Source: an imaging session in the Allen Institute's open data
# A neuron that listens widely: a mouse earns water with a putative interneuron in motor cortex

Make one or a few excitatory neurons fire in the upper layers of motor cortex and most of their neighbours do nothing, or become slightly quieter. In this mouse, 14 of 434 active cells broke that rule. Each answered stimulation at many separate sites, some of them hundreds of micrometres away. I will call these cells listeners. They were scattered among the others, yet with the stimulating laser off they burst together as one group.

One of the broadest listeners was the cell that the experimenter connected to a water spout, noting it as a "putative inhibitory cell". The session therefore shows what happens when reward depends on such a cell. The mouse succeeded from the first trial, using bursts that the whole group already produced. The rewarded cell's activity then sharpened modestly, while its map of local inputs stayed almost the same.

## The circuit and the experiment

Layer 2/3 of cortex consists mostly of excitatory pyramidal cells, with a minority of inhibitory interneurons. Work in brain slices has described a loop between them. A pyramidal cell firing a rapid train recruits somatostatin-containing Martinotti interneurons, through synapses that strengthen from spike to spike. These interneurons then inhibit other pyramidal cells nearby (Obermayer and colleagues, 2018).

This recording comes from primary motor cortex, 140 µm deep, in an eight-month-old female mouse in her 24th logged session. A virus supplied the calcium indicator GCaMP8s, in a form confined largely to cell bodies, to neurons regardless of type. A transgene put the light-gated channel ChRmine, along with a second green indicator, into excitatory cells of the Vglut2 lineage. Inhibitory cells should thus be visible, but excitable only through their synapses. No marker identified them.

The field measured about 830 by 420 µm. I inferred that scale from the size of the cell bodies, because the logged scale would make them implausibly large, and all distances depend on it. Activity is given as a percentage change from baseline fluorescence.

Before and after the task, a laser stimulated one site at a time for 82 ms, about once a second. About a third of the pulses were lost because the detector cut out. Forty-five of the 51 sites gave usable data, with about 18 repeats in each mapping. The targeted cell typically brightened by 190%. One or two close neighbours were often driven too, so a site means one cell or a very small cluster.

In the 19-minute task, the fluorescence of one conditioned neuron drove a water port toward the mouse. The port had to arrive within ten seconds, and after a reward the next trial waited for the neuron to fall quiet. In published experiments with this task, the conditioned neuron's activity roughly doubles within 40 trials while most other cells change little (Daie and colleagues, 2026 preprint).

## A few cells receive most of the detectable excitation

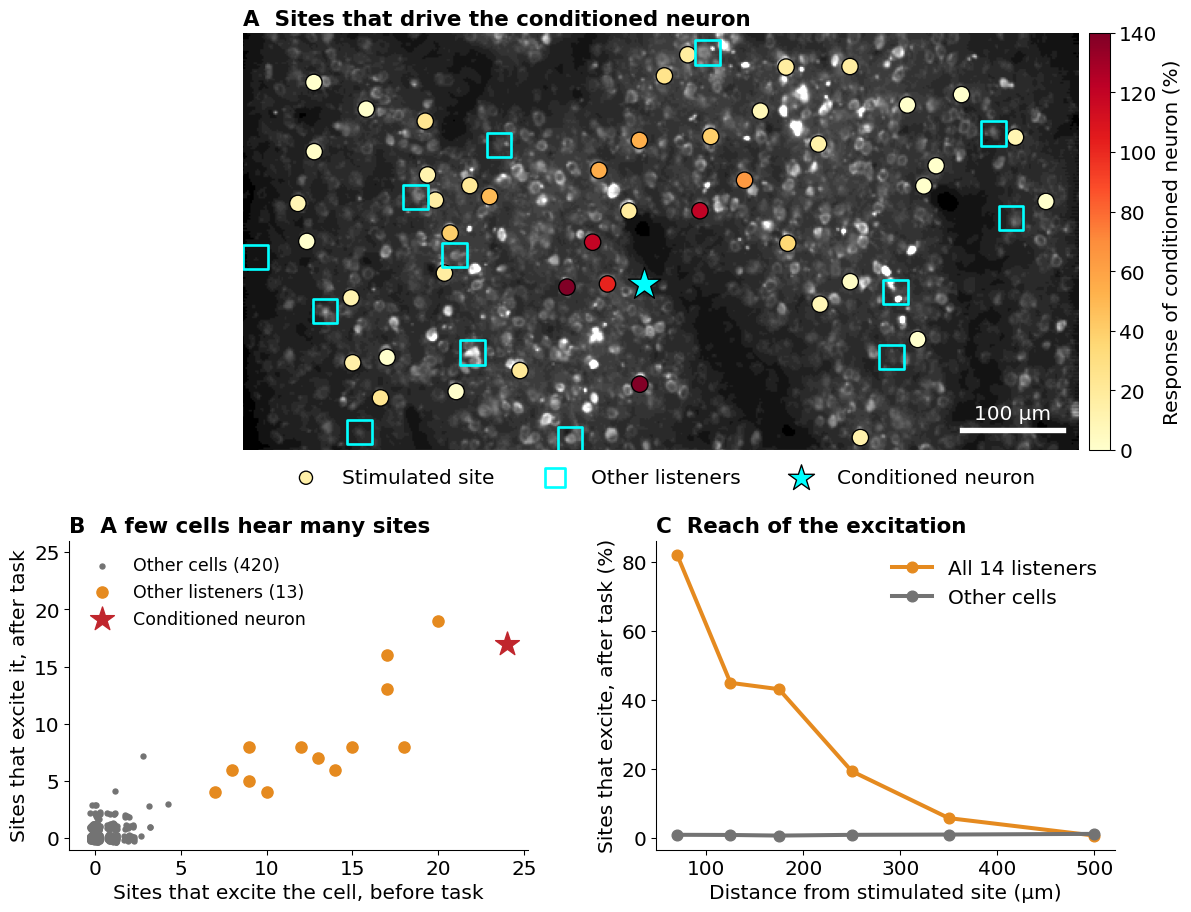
In the first mapping, each of the 14 listeners was excited by between 7 and 24 sites lying more than 40 µm away. Chance almost never gave a cell as many as six. Listeners made up 3% of the active cells. Several more turned up among the far more numerous dim or quiet cells, where responses are harder to detect. Counting all of these brings the share nearer 1%, so their true abundance is uncertain.

The second mapping, about half an hour after the first ended, provided an independent test. Listeners answered 82% of sites 40–100 µm away and 55% of all sites 40–200 µm away. The other 420 cells answered 0.8% of sites in that range, which is the chance rate. Of the 119 clearest responses at a distance, 92 belonged to listeners.

A listener's response fell to about a third with every 110 µm, and was essentially gone beyond 400 µm. These catchment areas overlapped. With both mappings pooled, every site recruited at least one listener, and the typical site recruited five.

The conditioned neuron led the first mapping, answering 24 of 44 sites, and came second in the next. It lay near the middle of the field, with many sites in reach, and may have been chosen for these responses. Its five best sites, 36–100 µm away, later raised its fluorescence by 135% on average, and did so detectably on 96% of pulses. A burst in one or a few excitatory cells was enough to drive it about as hard as a typical natural burst in the task.

The likely mechanism is dense convergence of local excitatory axons onto a cell that is easily brought to threshold. Calcium imaging misses inputs too weak to cause spikes, so the other cells may well receive many synapses that went unseen.

## Listeners answer late, and prefer particular inputs

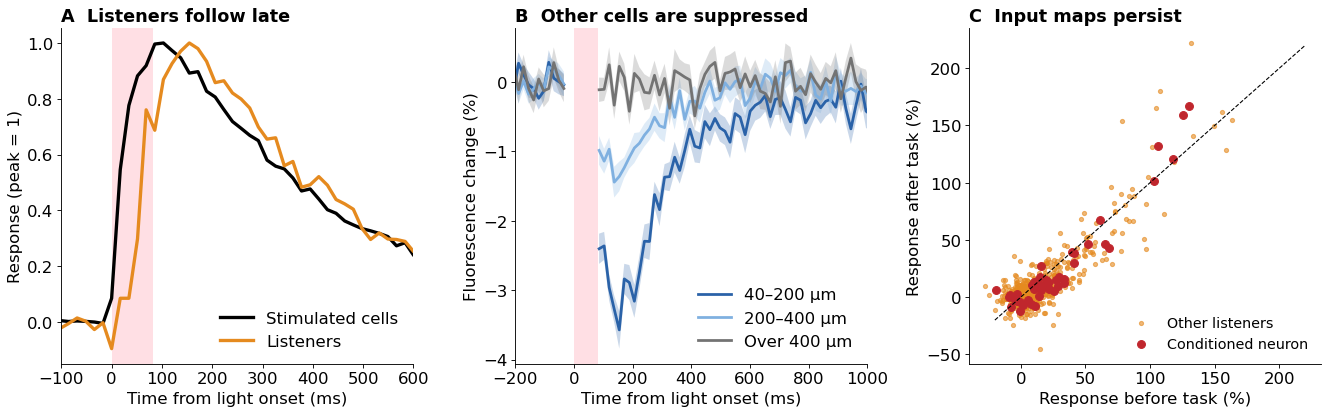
Stimulated cells peaked about 100 ms after light onset. Listeners peaked at about 155 ms. They seemed to rise mainly in the second half of the pulse, shaded pink in the figure, although the light itself contaminates those moments.

Stray light is a poor explanation for their responses. Cells at the fringe of the beam, probably driven by light directly, peaked as early as the targets. The targets themselves, which are demonstrably light-sensitive, were excited no more often than chance when the beam was aimed 40–200 µm away.

Distance did not determine everything. One site 76 µm from the conditioned neuron raised it by 149%, and another at 73 µm by only 19%. That contrast lay mainly in the sites: the first also drove the other listeners in reach strongly, and the second drove them weakly. Across listeners, departures from the distance rule repeated between the two mappings, with a median correlation of 0.83. Allowing for each site's general potency left about 0.7, so listeners also had preferences of their own.

The group's response revealed where a pulse had landed. From a single pulse, the 14 listeners identified the correct site among 45 on 35% of occasions, against 2% by chance. Their median error was about 70 µm. A set of 174 other cells, all well clear of the beam, managed only 5%. The overlapping catchments supplied nearly all of this information, with preferences adding only about four percentage points.

Listeners showed no clear memory of the previous pulse. Stimulating a nearby site 1.1 seconds earlier changed the next response by about 10% or less, which was within the noise.

A 50 ms delay is long for one synapse, but it suits synapses that need several spikes to build up. My best guess is that listeners are somatostatin interneurons. In visual cortex, bursts in single pyramidal cells recruited somatostatin cells but not parvalbumin cells (Kwan and Dan, 2012), although a later study found no interneurons recruited at all (Meyer and colleagues, 2018). Slower calcium signals in interneurons could also account for part of the delay.

## The rest of the neighbourhood is suppressed

The same pulses lowered the activity of other cells 40–200 µm away, and this held at all 45 sites. Their fluorescence fell by 2.1% on average over the 300 ms after the pulse. The trough, near 3.5%, came about 160 ms after light onset. Suppression was 0.8% at 200–400 µm and absent beyond that. The most active quarter of cells lost 2.8% and the least active quarter 0.8%, as expected if inhibition removes ongoing spikes. The background glow around the cells barely changed, so the dip belongs to the cell bodies.

Suppression thus had about the same reach and timing as the listeners' excitation. The simplest reading is the loop known from slices, with listeners as the inhibitory middle step.

The finer evidence for that reading is weak. Pulses that happened to recruit listeners more strongly suppressed neighbours slightly more, with a correlation of −0.14. However, distant cells showed part of the same relation (−0.08), which points to shared changes in brain state. Sites that recruited more listener activity in total did not reliably suppress more. No listener was itself a target, so their inhibitory action remains an inference. Unseen interneurons may do much of the work.

## Listeners burst as a group

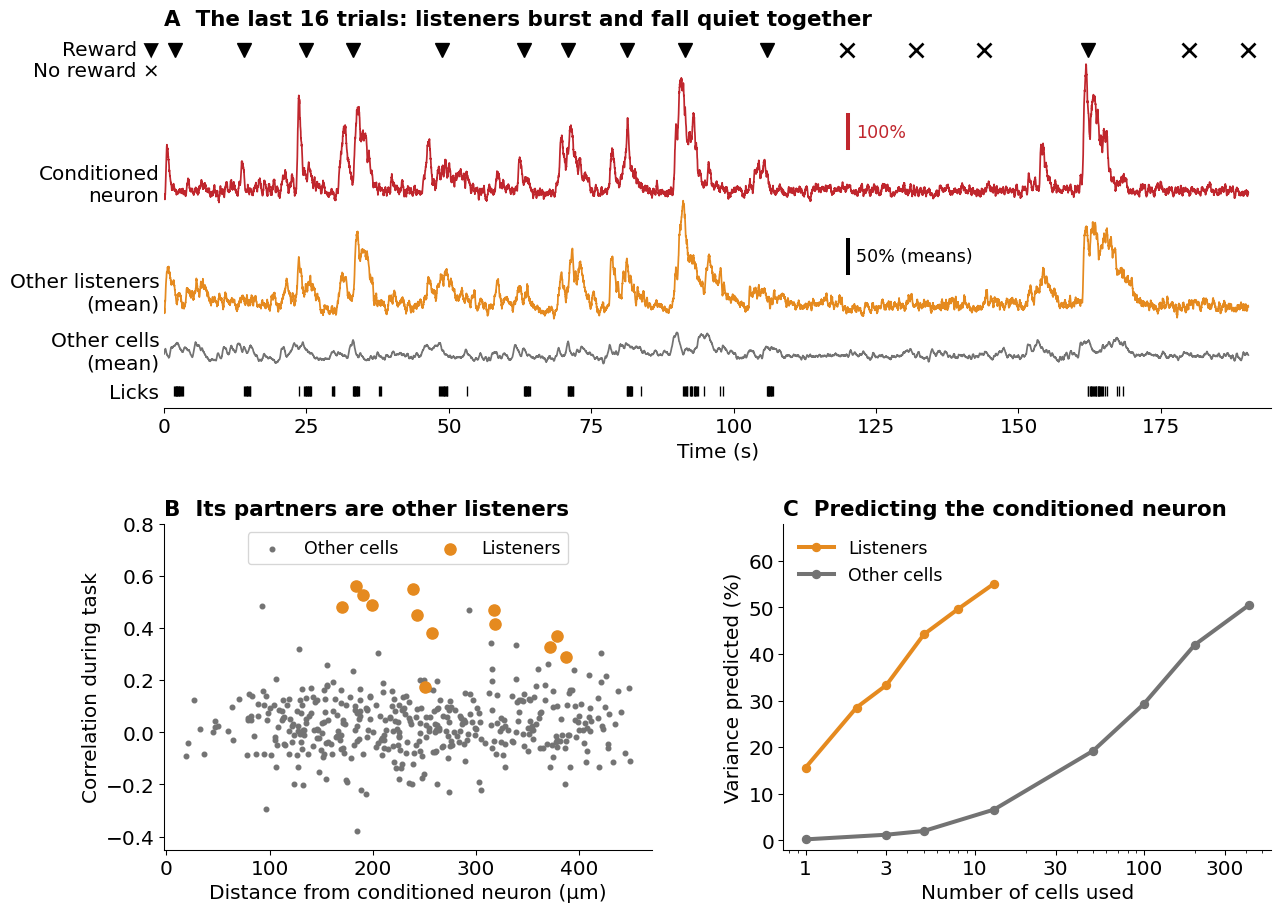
Listeners were identified only by their responses to stimulation, yet they also stood out in natural activity. During the task, the average correlation between two listeners was 0.30. Between other cells with equally clear signals it was 0.03. Listener pairs within 200 µm averaged 0.42, and pairs more than 400 µm apart still averaged 0.18.

Eight of the conditioned neuron's ten most closely correlated partners were listeners, lying 170–320 µm away. The other two were near misses, which answered five and eight sites when both mappings were pooled. The 13 other listeners predicted 55% of the variance in the conditioned neuron's activity in held-out stretches of the task. Thirteen other cells picked at random predicted 7%. The best thirteen, near misses included, predicted 41%, and more than 400 together reached 51%.

The task did not create this group. Listeners were correlated at 0.37 in the short rest just before it, and at 0.34 before the day's first stimulation. The conditioned neuron's pattern of partners at rest closely matched its pattern in the task (correlation 0.82). Licking, reward and trial timing explained little of the synchrony, as did the fluctuations of inactive cells that would betray brain motion. Allowing for all of these left a correlation of 0.23.

Shared input is the probable cause. Electrical coupling, which is known to link interneurons of the same type, could strengthen it.

## The group does not simply report local activity

A cell that pools its neighbours might be expected to follow their average. The listeners did so only weakly. During the task, their correlation with the mean of cells within 200 µm was 0.12, no higher than with distant cells (0.14). The mean of the whole field predicted under 2% of the conditioned neuron's variance.

Nor did that neuron follow the targets at its five most effective sites. Their correlations with it during the task ranged from −0.09 to 0.16, and three of them were almost silent. These cells are unlikely to have driven its natural bursts, but they are a tiny sample of its possible inputs.

At the end of the session the group fell quiet together. After 99 rewards in 102 trials, five of the last six trials went unrewarded, the final one being cut short. In the one success, the mouse left the water waiting for seven seconds. During the failed trials, the conditioned neuron's mean activity fell from 39% to 11% above baseline. Some fall is implied by failure, but all 13 other listeners fell too, on average by about half. The conditioned neuron had not faded: its two largest bursts of the task came in trials 101 and 106.

The average of the remaining cells barely moved, from 36% to 34%, but this hid a split. The 180 or so that were usually active as the port approached lost about a third of their activity, while the rest held steady or rose slightly. In this one episode, listeners were a strongly affected part of a wider task-related population.

My guess is that listeners are governed by a signal tied to movement or engagement, carried by a particular subset of excitatory cells or by a neuromodulator. Acetylcholine is a candidate, since it promotes the recruitment of Martinotti cells in slices (Obermayer and colleagues, 2018). Neither body movement nor pupil size was available to test this.

## The mouse used existing bursts, and sharpened them a little

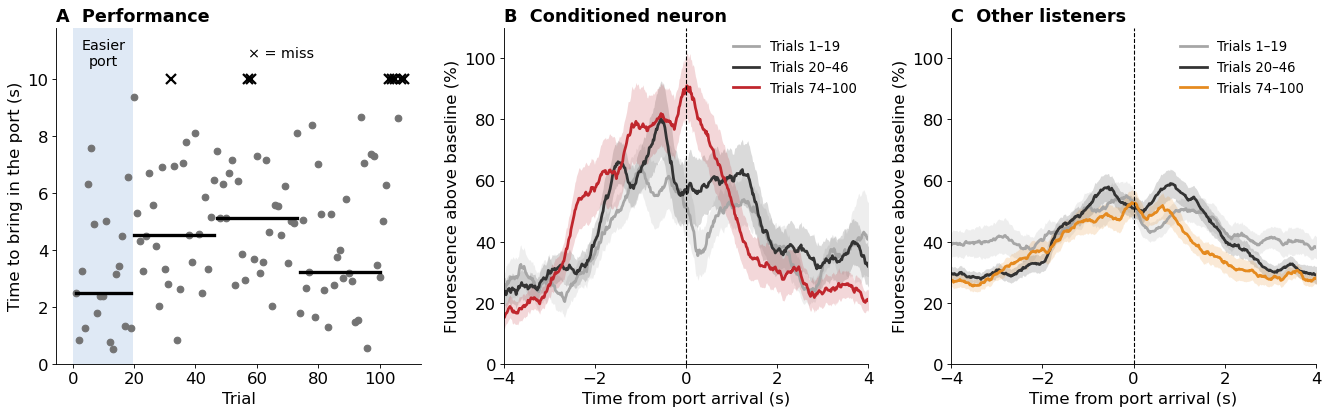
The conditioned neuron predicted the port's movement better than any other cell, as the task dictates, leading it by about 0.9 seconds. Much of that lag probably arose in the apparatus. On average the neuron was halfway up two seconds before the port arrived and peaked 0.6 seconds before, whereas licking usually began on arrival. It had plenty of company: 41% of all cells, including 10 of the 14 listeners, were more active before arrival than before the trial. Only 5% were less active.

The mouse was rewarded on 97 of the first 100 trials, so there was little room to improve. Around trial 20 the port began to move about 45% less for the same fluorescence, probably because the experimenter made the task harder. Median time to arrival lengthened from 2.5 seconds to 4.5 and then 5.1, before recovering to 3.2 in trials 74–100. That recovery is weak evidence of learning. The trend was not statistically reliable, and the port had also regained some of its sensitivity.

The neuron's activity became more concentrated in time, while its overall mean hardly changed, going from 38% to 41%. In the two seconds before arrival, it rose from 54% in the first 19 trials to 74% in trials 74–100, with much of the gain coming after trial 80. A harder port demands more activity, but most of the rise remained when every trial was replayed with the same port sensitivity. Between trials the neuron fell from 32% to 19%, and the other listeners quietened in about the same proportion.

Before arrival, however, the other listeners averaged 49% at first and 46% later. The conditioned neuron thus pulled ahead of its group, and kept doing so after the task became harder (correlation of its lead with trial number, 0.31).

The change was not unique to it. Two other listeners rose at least as steadily, and two clearly declined. At least 41 cells in the field increased faster. Trials were also largely independent of each other: neither burst size nor time to arrival resembled that of the previous trial.

This is far from the rapid doubling reported for the task, but the neurons in those experiments were chosen for having little task-related activity at the start. A plausible explanation here is that an experienced mouse already had an action or state that recruited the listeners, and only needed to time it. With a task this easy, the session cannot show how far such a cell could be trained.

## Conditioning left the input map largely intact

One hundred rewards did little to alter which sites drove the conditioned neuron. Its responses before and after the task correlated at 0.95, as the last panel of the second figure shows. The median across listeners was 0.88.

Its average response to sites 40–300 µm away ended at 93% of the starting value, with a 95% interval of 85–102%. Strong nearby inputs held up, while weaker, more distant ones declined from 24% to 18%. Targets that had been more correlated with it during the task gained no advantage (correlation 0.02), although many were too quiet for a fair test.

The other listeners typically kept only 72% of their response, which might suggest that reward protected the conditioned neuron's inputs. However, they ranged from 46% to 127%, and two did better than the conditioned neuron. The targets' own responses also fell by a tenth, and the image drifted during the second mapping. Fatigue, drift or a less engaged mouse could explain the decline. Daie and colleagues did find connectivity changes with learning, but across days and many sessions. A small change in one cell could have escaped detection here.

## What this session adds

In this one patch of cortex in one mouse, the spikes evoked by local excitation were concentrated in a few percent of the active cells, while the rest were mildly suppressed. Those few cells had stable, individual input maps. In natural activity, they nevertheless followed each other far more closely than they followed their neighbours.

That they are somatostatin interneurons, and that they cause the suppression, are hypotheses that a cell-type label and direct stimulation could settle. Whatever their identity, rewarding one of them meant rewarding a signal that was more than half shared with a group spread across the whole field.

